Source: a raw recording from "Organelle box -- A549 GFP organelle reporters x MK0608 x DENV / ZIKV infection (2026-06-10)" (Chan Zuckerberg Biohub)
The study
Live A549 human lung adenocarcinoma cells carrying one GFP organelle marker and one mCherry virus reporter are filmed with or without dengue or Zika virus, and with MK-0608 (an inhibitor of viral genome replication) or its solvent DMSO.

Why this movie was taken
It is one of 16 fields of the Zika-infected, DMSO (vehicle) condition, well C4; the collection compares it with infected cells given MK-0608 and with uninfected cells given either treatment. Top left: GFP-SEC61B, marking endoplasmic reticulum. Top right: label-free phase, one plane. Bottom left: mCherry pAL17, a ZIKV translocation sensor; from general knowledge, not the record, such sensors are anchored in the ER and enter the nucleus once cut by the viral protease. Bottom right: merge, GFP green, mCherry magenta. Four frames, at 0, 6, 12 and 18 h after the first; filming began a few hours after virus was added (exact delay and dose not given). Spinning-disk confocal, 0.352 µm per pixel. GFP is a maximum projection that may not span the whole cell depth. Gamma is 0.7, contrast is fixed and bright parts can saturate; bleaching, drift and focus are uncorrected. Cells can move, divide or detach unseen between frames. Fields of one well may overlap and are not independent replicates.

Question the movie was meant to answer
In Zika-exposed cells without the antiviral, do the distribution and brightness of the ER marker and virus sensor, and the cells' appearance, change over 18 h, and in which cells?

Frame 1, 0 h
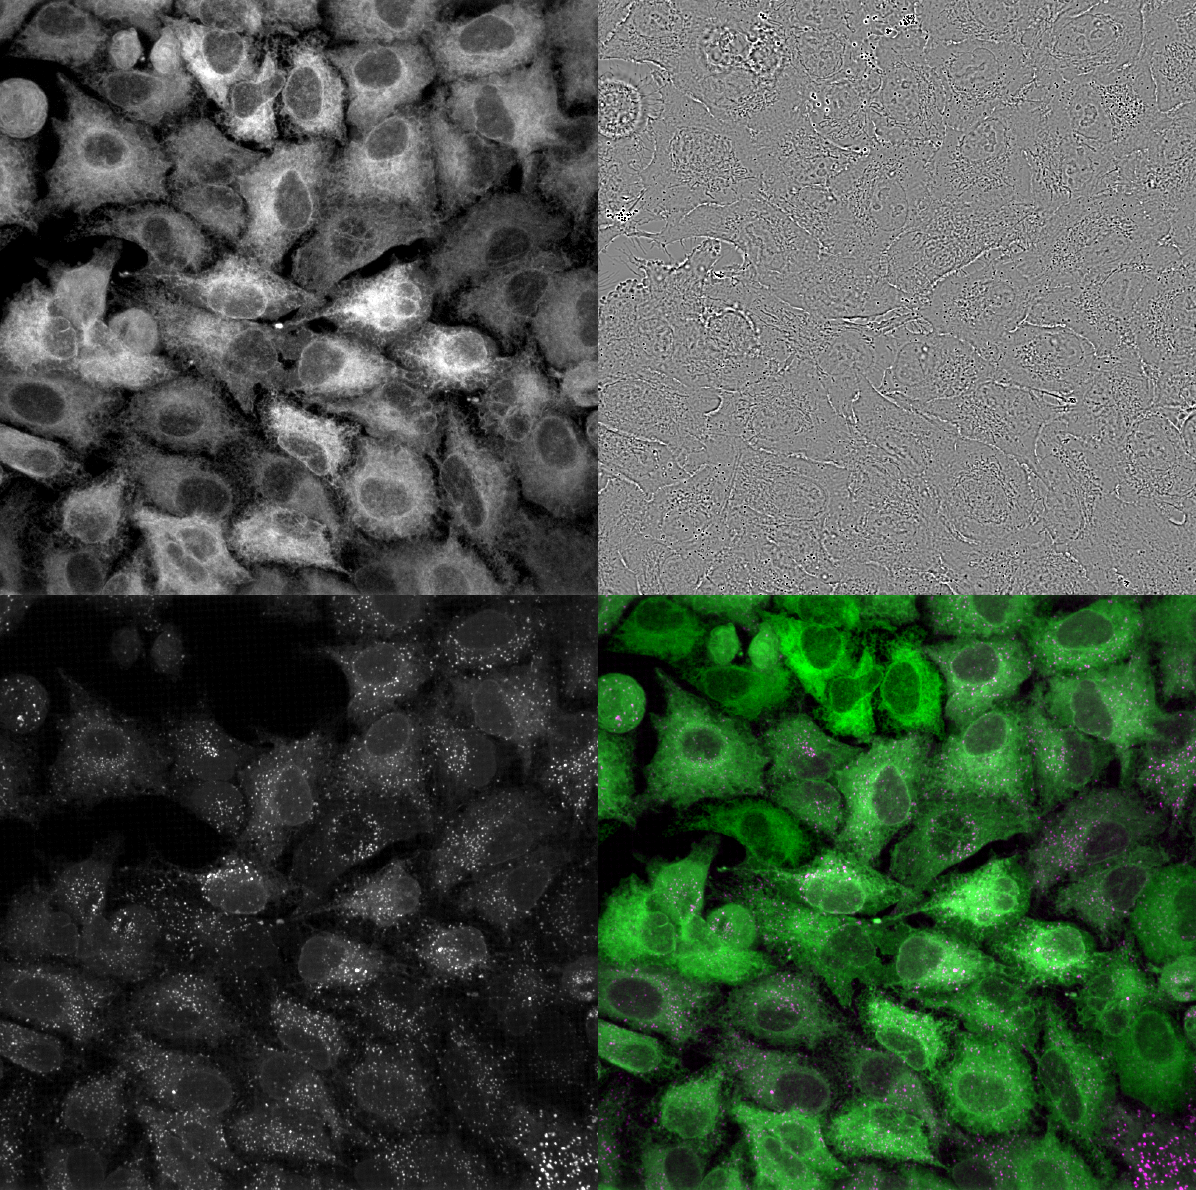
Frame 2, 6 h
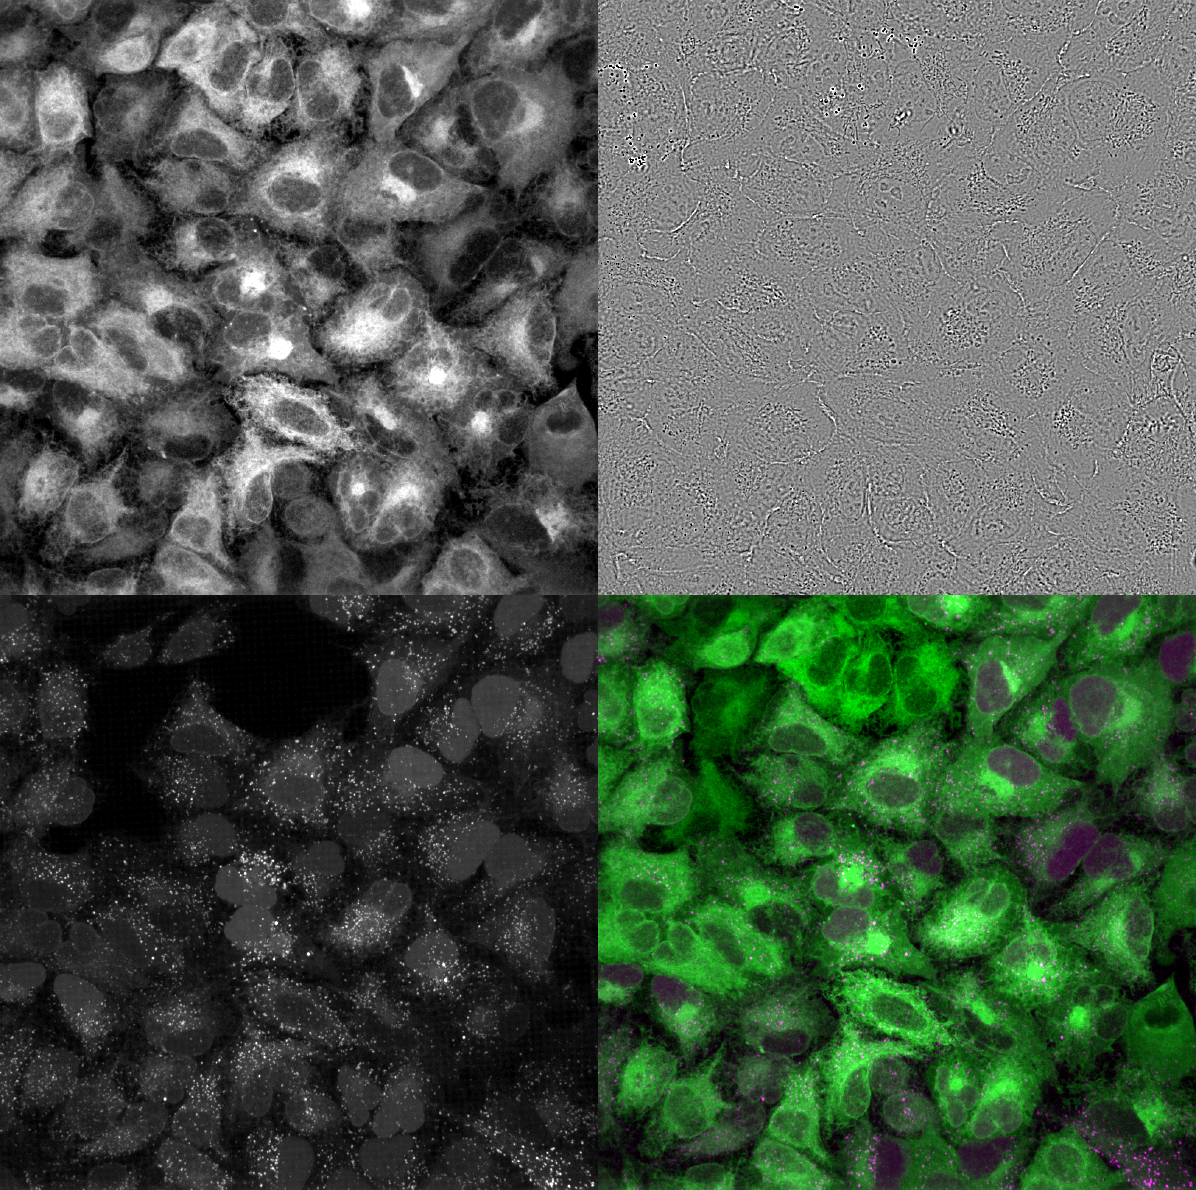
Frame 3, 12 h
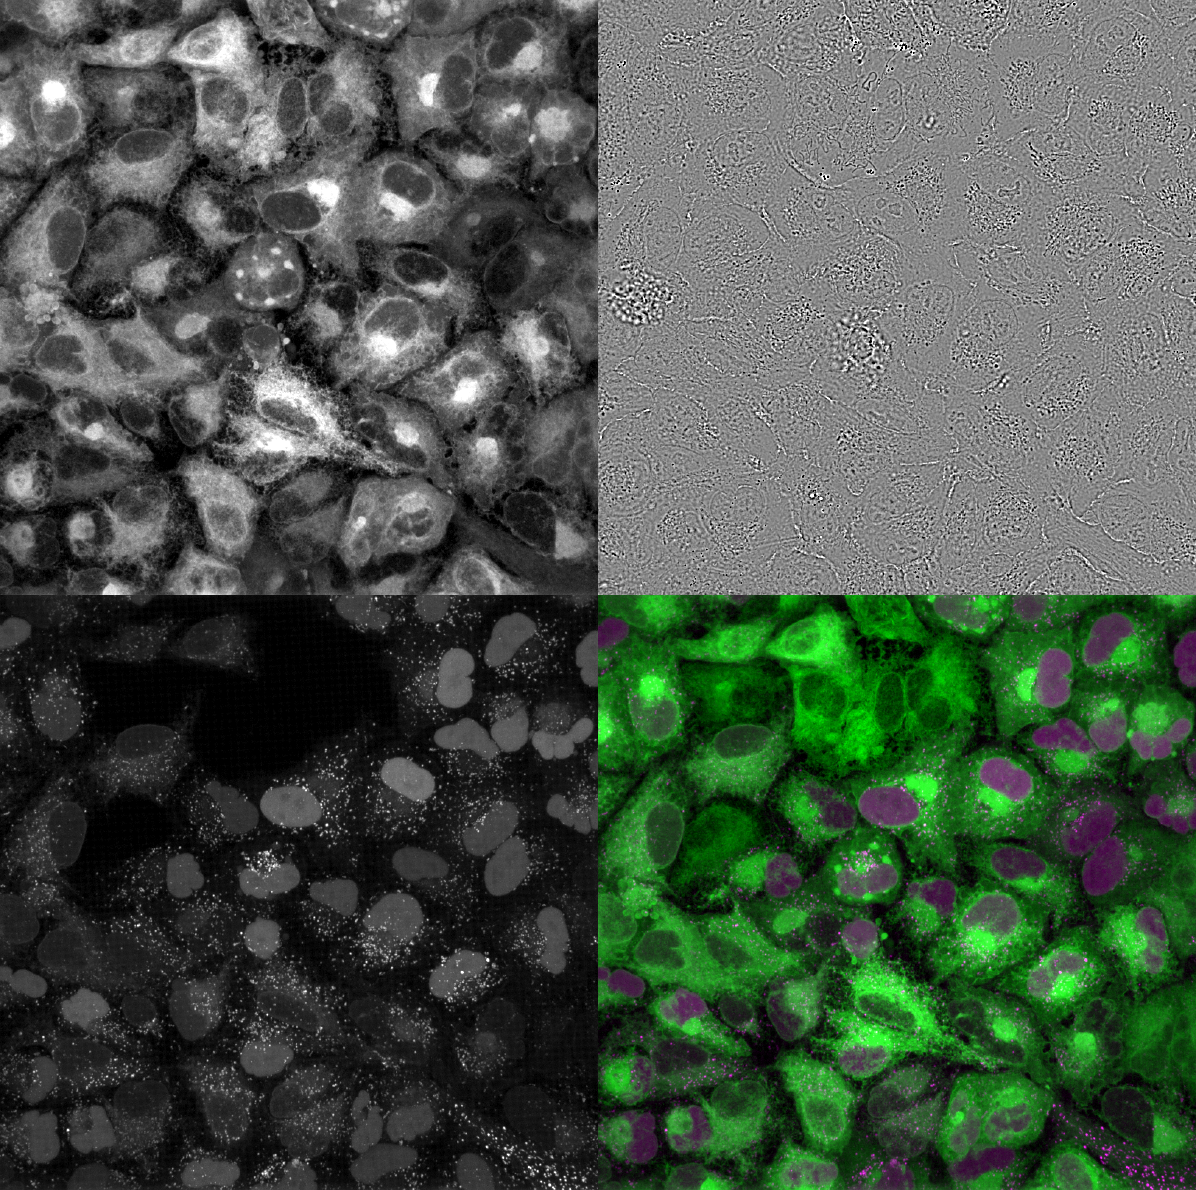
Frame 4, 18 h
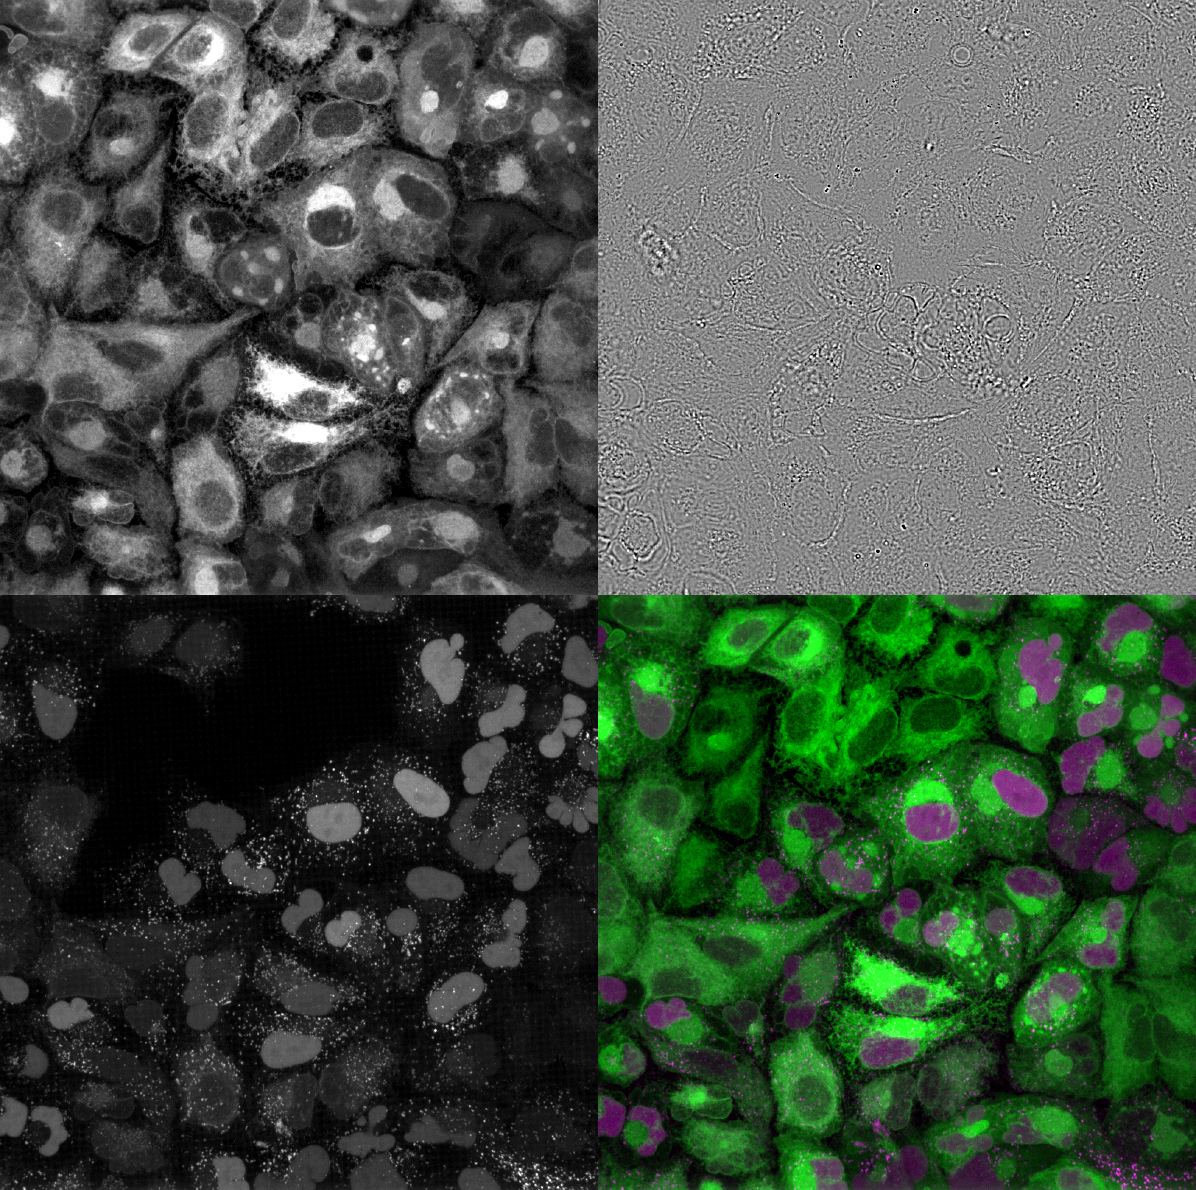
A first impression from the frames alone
Nuclei go from indented to deeply lobed around a dense ER mass while still holding the sensor. Frames: SEC61B masses sit in nuclear indentations at 6-12 h. By 18 h several nuclei appear as two to four rounded lobes arranged around a mass, and mCherry still fills every lobe with a sharp edge. Inference: sensor retention suggests the lobes remain sealed and import-competent, which argues against simple apoptotic fragmentation. The mass, or a cytoskeletal cage round it, may mould a softened nucleus. Whether the lobes are still joined or are separate micronuclei cannot be told here. Some nuclei were lobed at 0 h and in uninfected cells, so only the severity and the pairing with masses are notable.

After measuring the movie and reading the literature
Some Zika-infected nuclei become lobed beside ER masses
In three fields of one Zika-infected well, dense balls of endoplasmic reticulum formed beside nuclei and about two in five of the clearly sensor-filled nuclei were notched or lobed at 18 h, with the virus sensor almost equally bright in every lobe.

What could not be tested comes first: no lamin, DNA, tubulin, vimentin, caspase or bleaching data exist here, so cause, envelope sealing and lobe connection are open. Simple moulding also fared badly in the one measurement made: in the main field nuclei with a brighter neighbouring ER were more convex, not less (rho +0.46), though that index and segmentation are poor.

What is seen is clear in individual cells. The ER marker is spread at 0 h; dense masses lie beside nuclei by 6 h; by 12-18 h some nuclei are beans, clovers or chains of lobes beside or round a mass, each lobe filled with mCherry. Strongly non-convex nuclei make up 44 of 107 clearly sensor-filled nuclei at 18 h over three fields, against 18 of 61 at 12 h; one field is flat, so a population rise is not established. In label-hidden tiles, nuclei with three or more lobes were 8/29 in infected cells at 12 h, 2/29 at 18 h, 3/29 with MK-0608 at 18 h, 0/20 at infected 0 h and 0/60 uninfected. Infection is thus associated with more multilobed nuclei at 12 h, but the antiviral comparison is inconclusive (also 4/8 by solidity), all untreated infected fields come from one well, and lobed nuclei exist at 0 h and without virus.

Lobes of one nucleus differ by about 3-5% in sensor brightness at 18 h, and the nucleus-to-surround ratio resembles that of less lobed nuclei. This shows retention of the sensor and disfavours ordinary apoptotic fragmentation; it does not show active import. Bridges were seen in one cell. Projection could exaggerate indentation or merge neighbours in any one cell, but is unlikely to make sharp-edged lobes and bridges throughout.

The likeliest account is the known Zika replication compartment distorting the nucleus: bean-shaped nuclei beside it are published (PMC8699624), as is a caged mass at the organising centre of A549 cells (PMC13288479). Against bulk pressure alone, at least two nuclei beside large masses stay smooth and clefts form on the far side. MK-0608 cells with filled, smooth nuclei suggest sensor cleavage is not sufficient. The record reports no nuclear shape. What remains new is modest: live images of sensor-retaining multi-lobed nuclei, a severe form of a known distortion. Three-dimensional imaging every 10-15 min with lamin and cytoskeletal markers would decide the mechanism.

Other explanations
1. Existing lobing of this line, merely revealed when the sensor fills nuclei (30%): lobed nuclei at 0 h and uninfected; against, 8/29 multilobed in infected 12 h tiles versus 0/60 uninfected and 0/20 infected 0 h, and the apparent sequence in a check.
2. Cytoskeletal pulling or envelope softening, with the mass only marking the same centre (35%, overlaps the leading account): fits clefts away from the mass; untested.
3. Apoptotic fragmentation (10% for most lobed nuclei; likely for some rounded cells): against, no consistent area loss and retained sensor; no DNA or caspase marker.
4. Failed division giving several nuclei or micronuclei (15-20% for some cells): multinucleate cells exist at 0 h; equal brightness does not prove connection.
5. Projection or segmentation (under 10% for existence, more for any one cell): a maximum projection of GFP can stack a mass over or under a nucleus and make it look indented, and neighbouring nuclei can overlap into false lobes. mCherry edges agreeing with GFP rims and sharply bounded bridges argue against it as the whole story.
6. Sensor cleavage itself (under 5%): at least three sensor-filled nuclei without an obvious mass are smooth under MK-0608 (by eye).
Percentages overlap because several may act together.

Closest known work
Nearest, PMC8699624 (opened, passages): Zika viroplasm beside the nucleus in 79% of infected cells at 24 h, nucleus 'typically distorted into a concave bean-like shape' (Fig 1a-e,h and Movie S1 by text). Same: mass and indentation. Left as new: several lobes, followed live, each retaining a nuclear sensor; SNB19 cells there (Fig 2 legend).
PMC13288479 (opened, passages): Zika and West Nile in A549, ER/replication mass at the MTOC in a vimentin cage, microtubule cage round mass and nucleus, delayed death pathways. Nuclear lobing not quantified in the passages read.
PMC13517270 (opened, passages): NS3 alone builds a similar compartment; no lobing in passages read.
PMC9640912 (opened, passages): live ER plus protease-cleaved nuclear reporter in flavivirus infection; no lobing in passages read.
PMC7381349 (opened, passages): Zika organelle changes; no lobing in passages read.
PMC7354628 (abstract only): viral protease cleaves nucleoporins, so intact import should not be assumed.
PMC516025 (abstract only): cytoskeletal perturbation alters lobulation in HL-60 cells.
PMC12968617 (abstract only): vimentin shrinks to a cage in dengue/Zika infection.

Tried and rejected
Loose mCherry segmentation counted whole cytoplasms at early times and in controls. Taken at face value it goes against the finding: median solidity in main rises from 0.803 at 0 h to 0.879 at 18 h, and uninfected 18 h (0.848) is lower than infected; contours overlaid at 18 h show it tracing cytoplasm in dim cells, so it is not used for shape comparison. GFP dark-hole segmentation picked up gaps and missed lobed nuclei. One script gave no output and was rewritten. The mass/solidity correlation went against simple moulding and is reported. Automated infected-versus-uninfected shape comparison was impossible, so label-hidden tiles were scored, with the limits stated.

